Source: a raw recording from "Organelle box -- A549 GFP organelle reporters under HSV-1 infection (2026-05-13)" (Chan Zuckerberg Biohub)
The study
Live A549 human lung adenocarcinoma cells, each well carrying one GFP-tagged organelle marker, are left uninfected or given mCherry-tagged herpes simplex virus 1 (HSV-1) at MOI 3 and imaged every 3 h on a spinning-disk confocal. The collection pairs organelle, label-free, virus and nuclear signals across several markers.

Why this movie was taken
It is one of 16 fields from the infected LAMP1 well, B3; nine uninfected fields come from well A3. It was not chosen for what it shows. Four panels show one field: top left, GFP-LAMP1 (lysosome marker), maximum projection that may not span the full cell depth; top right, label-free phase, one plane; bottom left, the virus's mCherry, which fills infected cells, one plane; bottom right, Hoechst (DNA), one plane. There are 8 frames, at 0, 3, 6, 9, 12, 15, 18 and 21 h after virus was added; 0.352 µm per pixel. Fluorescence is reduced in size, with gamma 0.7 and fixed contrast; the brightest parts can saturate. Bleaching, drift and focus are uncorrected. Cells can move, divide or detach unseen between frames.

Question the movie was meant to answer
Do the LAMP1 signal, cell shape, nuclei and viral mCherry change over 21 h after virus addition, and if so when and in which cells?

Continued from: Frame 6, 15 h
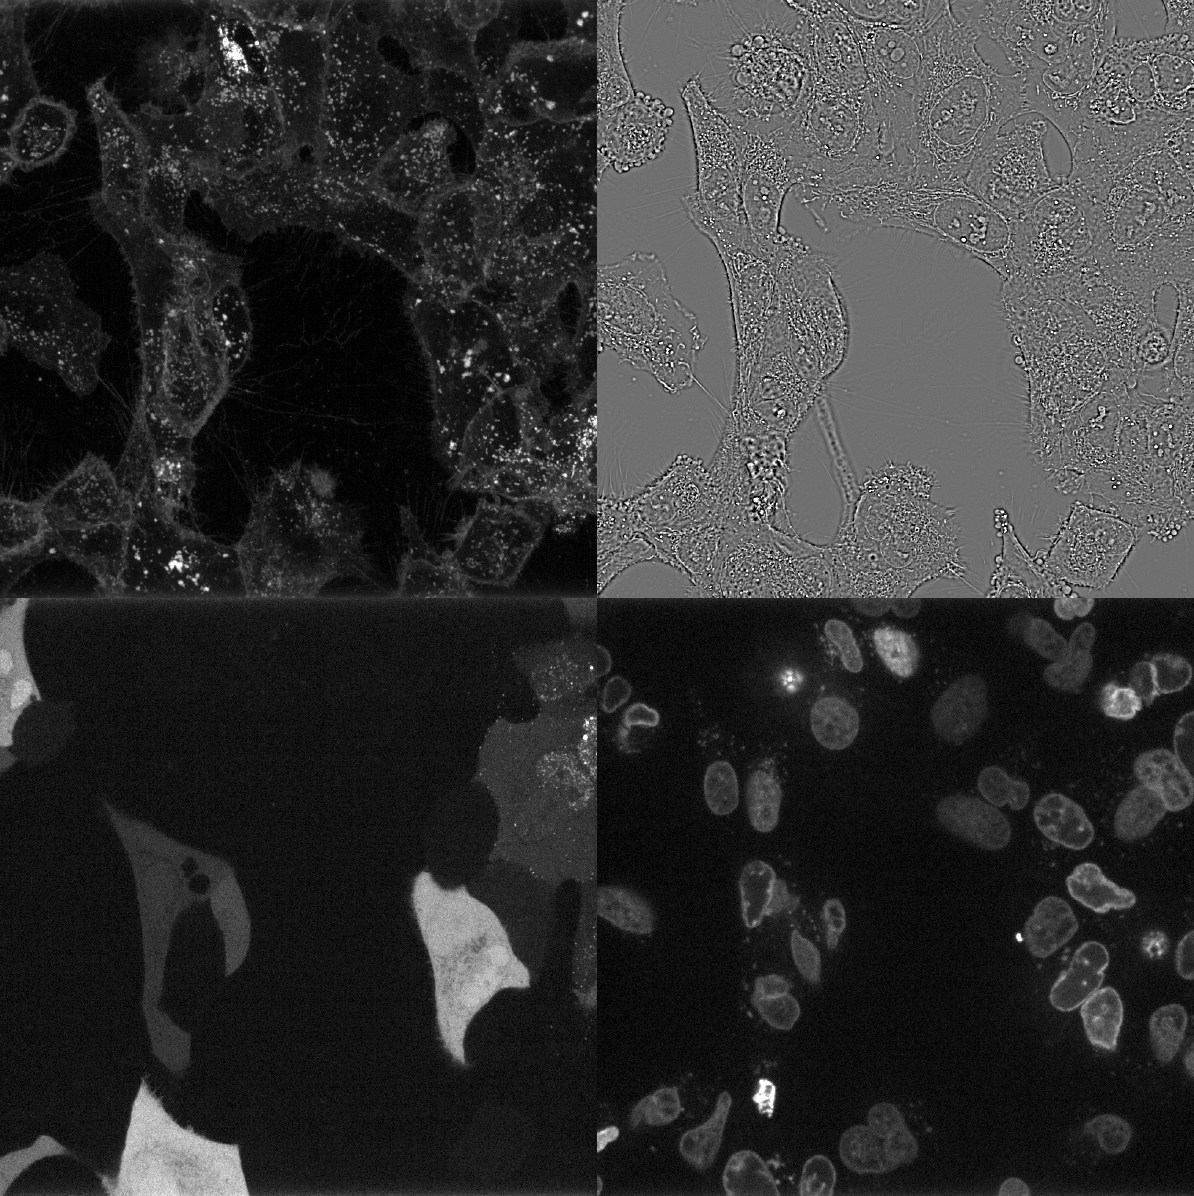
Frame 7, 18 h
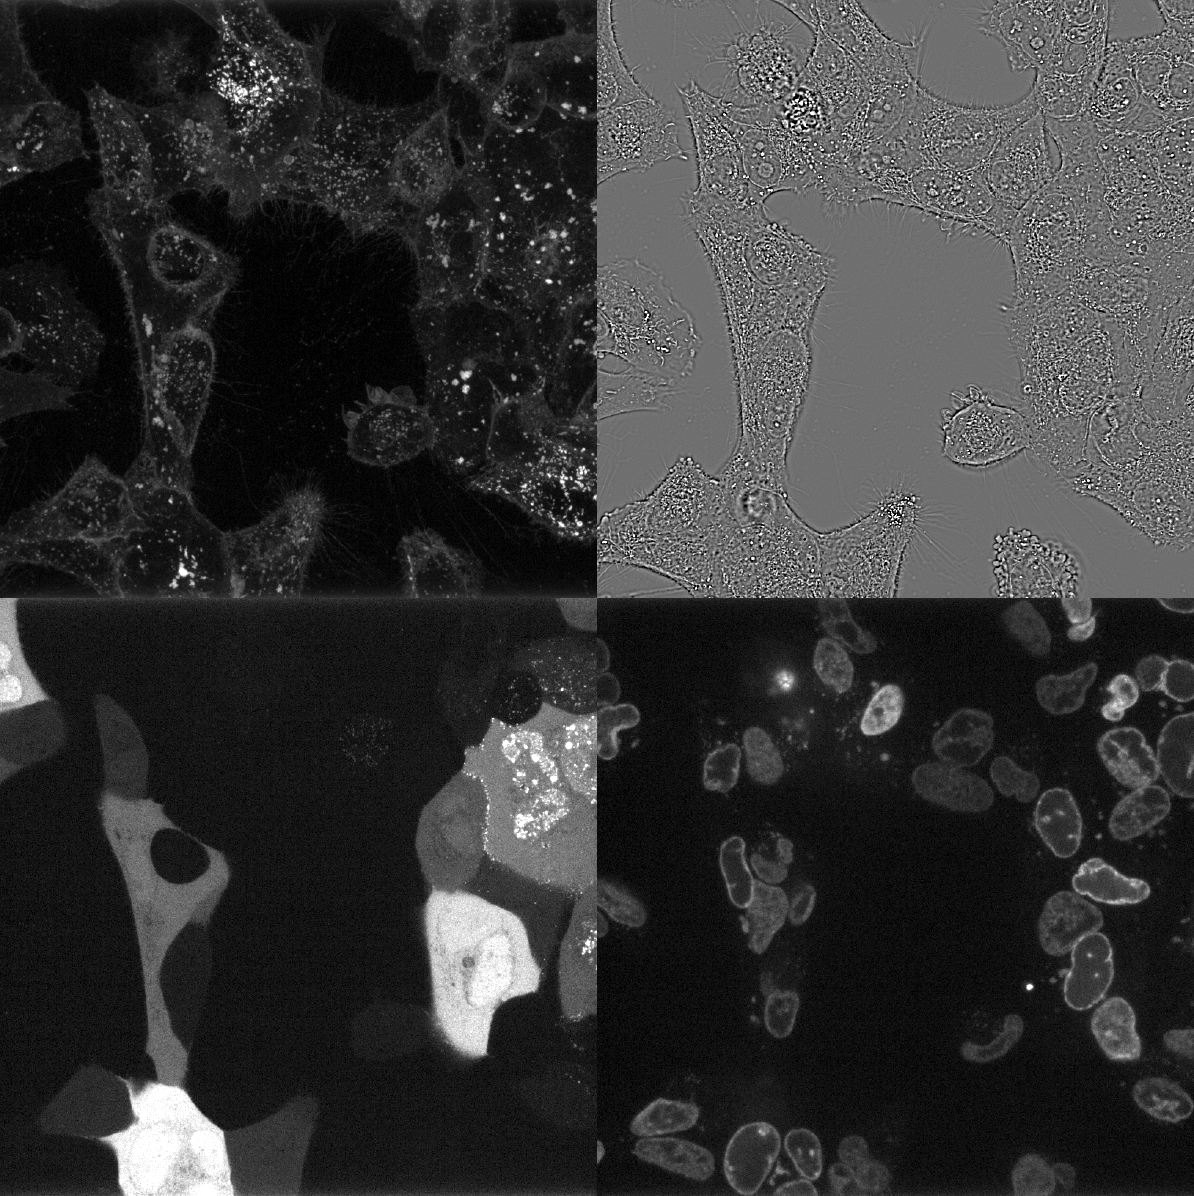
Between 15 and 18 h, infection spreads through more of the sheet, and viral protein concentrates further in specific places. mCherry rises in the left column and newly fills several neighbours. In the right-hand bright cell it stays about a tenth stronger in the nucleus than in the cytoplasm, and both brightest cells have chromatin in thin rims. The large upper-right cell, already punctate over its nuclei, brightens strongly; its nuclear spots become bright clusters over remodelled chromatin, and puncta line its border. If the reporter is fused to a structural protein, these could be assembly sites and particles gathering at contacts, but aggregates are possible; tags on the capsid protein VP26 can aggregate in nuclei, often without capsids (PMC3432071). A dark cell above the gap has puncta only over its altering nucleus, so nuclear accumulation can precede visible filling.

LAMP1 bodies look coarser in several right-hand and left-column cells, while others stay finely punctate.

A faintly positive cell in the gap is rounded and blebbed with a crescent nucleus, perhaps the lower-right cell that had smoothed, and an mCherry-dark cell below the gap is heavily blebbed. The blebbed upper-left cell has respread, so rounding is not always terminal. The condensed left-column nucleus is no longer visible, probably detached or out of focus.

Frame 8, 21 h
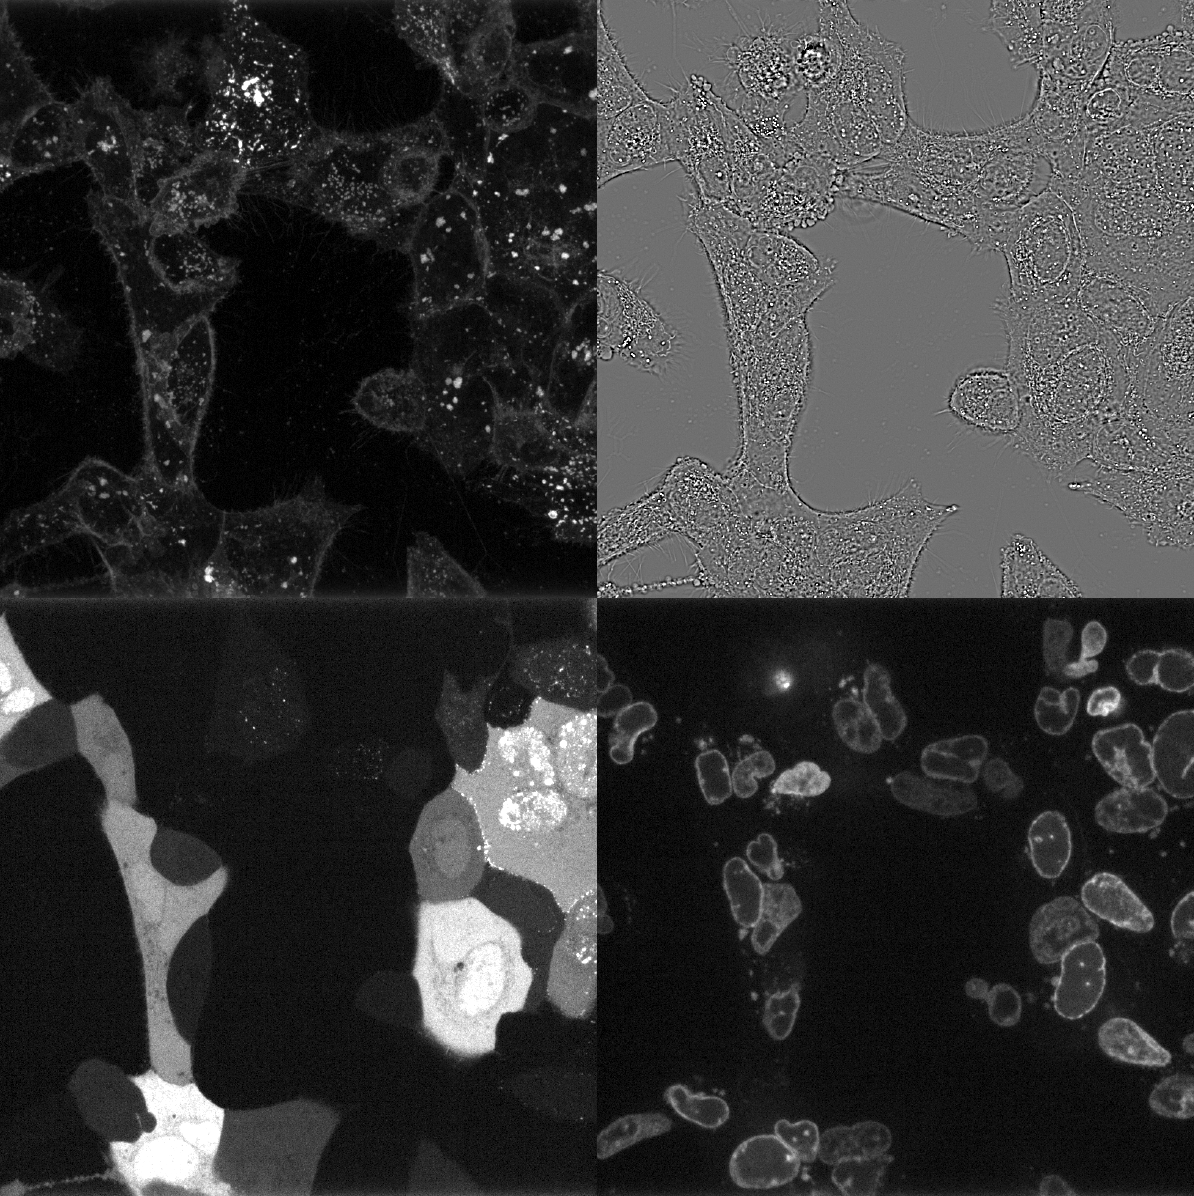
By 21 h the infection is deepening and still recruiting cells, with no wholesale cell loss in this field. The dark oval cell within the left column now expresses mCherry, and the column cells around it brighten. In the upper-right cell, nuclear mCherry clusters and border puncta intensify, while its right-edge neighbour builds similar nuclear puncta. The LAMP1-crowded cell above the gap also becomes faintly positive, with puncta over its nuclei rather than on most of its lysosomal residue. The upper-right cell's several nuclei appear to share one mCherry-filled cytoplasm, so virus-induced fusion is possible, but it may have been multinucleate already.

Rimmed, hollowed chromatin is now common, including in faint or dark cells. LAMP1 bodies average about 2.6 µm² in mCherry-positive areas and 1.6 µm² in dark ones, perhaps through lysosome fusion or clustering. Their falling number is less telling, since it also falls in uninfected fields. The cell with nuclear puncta above the gap keeps fine LAMP1 dots, so coarsening is not uniform.

An mCherry-dark cell at the upper left is contracted and blebbed with a bright, lobed nucleus, probably stressed or dying. The blebbed cells in and below the gap have smoothed, again showing reversibility, and the latter is now positive. About a third of this field is bare, whereas two uninfected fields had closed nearly all their gaps, so retraction goes with the infected well.

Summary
HSV-1 expresses its genes in a cascade and builds replication compartments that displace host chromatin, while LAMP1 reports the late endosomes and lysosomes the infected cell still carries. From 0 to 6 h these A549 cells showed no detectable mCherry, kept ordinary nuclei and held scattered LAMP1 puncta, though the sheet had begun to part at some borders. Reporter appeared between 6 and 9 h in a few cells, rose sharply by 12 h, and spread unevenly to about 38% of the field by 21 h. This stagger probably reflects different virus dose and start time, as HSV-1 onset is known to vary by more than 3 h between cells (PMC5671993), and second-round infection could contribute late. Chromatin became rimmed and hollow from 9 h, in some cells while reporter was still faint or absent. From 15 h, LAMP1 in many positive cells gathered into larger bodies, clearest at 21 h. The sheet meanwhile retracted into bands linked by fibres, while uninfected sheets closed their gaps. Some cells rounded or died and some blebbed cells respread, but most remained attached.

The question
Yes, all four change, at different times and in different cells. mCherry is absent through 6 h, faint in three or four cells at 9 h, established at 12 h, and strong but very unequal at 21 h. Nuclear rimming starts at 9 h in the first positive cells; by 21 h strong rims mark 14 of 33 measured nuclei, against 0 of 40 and 1 of 36 in two uninfected fields. It includes some faint or dark cells. LAMP1 coarsening is clear at 15 h in the brightest cells and widespread but not universal at 21 h, when bodies average 2.6 µm² in positive and 1.6 µm² in dark areas, and 1.1 µm² in both uninfected fields. The number of bodies and mean LAMP1 signal also fall without infection, so those declines cannot simply be credited to virus. Cell shape changes most between 9 and 15 h: bare area grows from about 2% to 24%, then to a third by 21 h, often beside mCherry-dark cells. Uninfected fields went the other way, from 28% and 22% bare to under 2%, and a second infected field also reopened. Retraction therefore goes with the infected well, though with one well of each kind the cause is not proved, nor why dark cells take part. Three-hour gaps and cell movement limit tracking.

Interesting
1. mCherry takes two patterns. Some cells fill diffusely, then are slightly stronger in the nucleus; upper-right cells carry nuclear puncta from 9 h and later border puncta, and a dark cell above the gap has puncta over its nucleus without filling. Both patterns recur in a second infected field. This could mean capsid assembly, aggregation (known for some VP26 tags, PMC3432071) or a mixed virus stock. The difference is clear, its cause uncertain; lysosomal autofluorescence explains some other puncta. Test by capsid (VP5) staining and plaque-purifying the stock.

2. Some cells change before reporter shows. Chromatin rims appear with faint mCherry, as at 12 h on the left, and a blebbed lower-right cell and beaded cells on the left became positive only later. Nuclear shape might therefore reveal infection earlier than mCherry. I am moderately confident, since stress could also alter chromatin, and one rimmed but still filled nucleus at 12 h stayed in a dark cell to 21 h. Test by staining ICP4 and ICP8 and imaging every 30 minutes.

3. Several upper-right nuclei share one mCherry-filled cytoplasm at 21 h. This could be virus-induced fusion or an already multinucleate cell; clustered and multilobed nuclei also occur in uninfected fields, so my confidence is low. Test by mixing cells with two cytoplasmic labels and following their membranes.

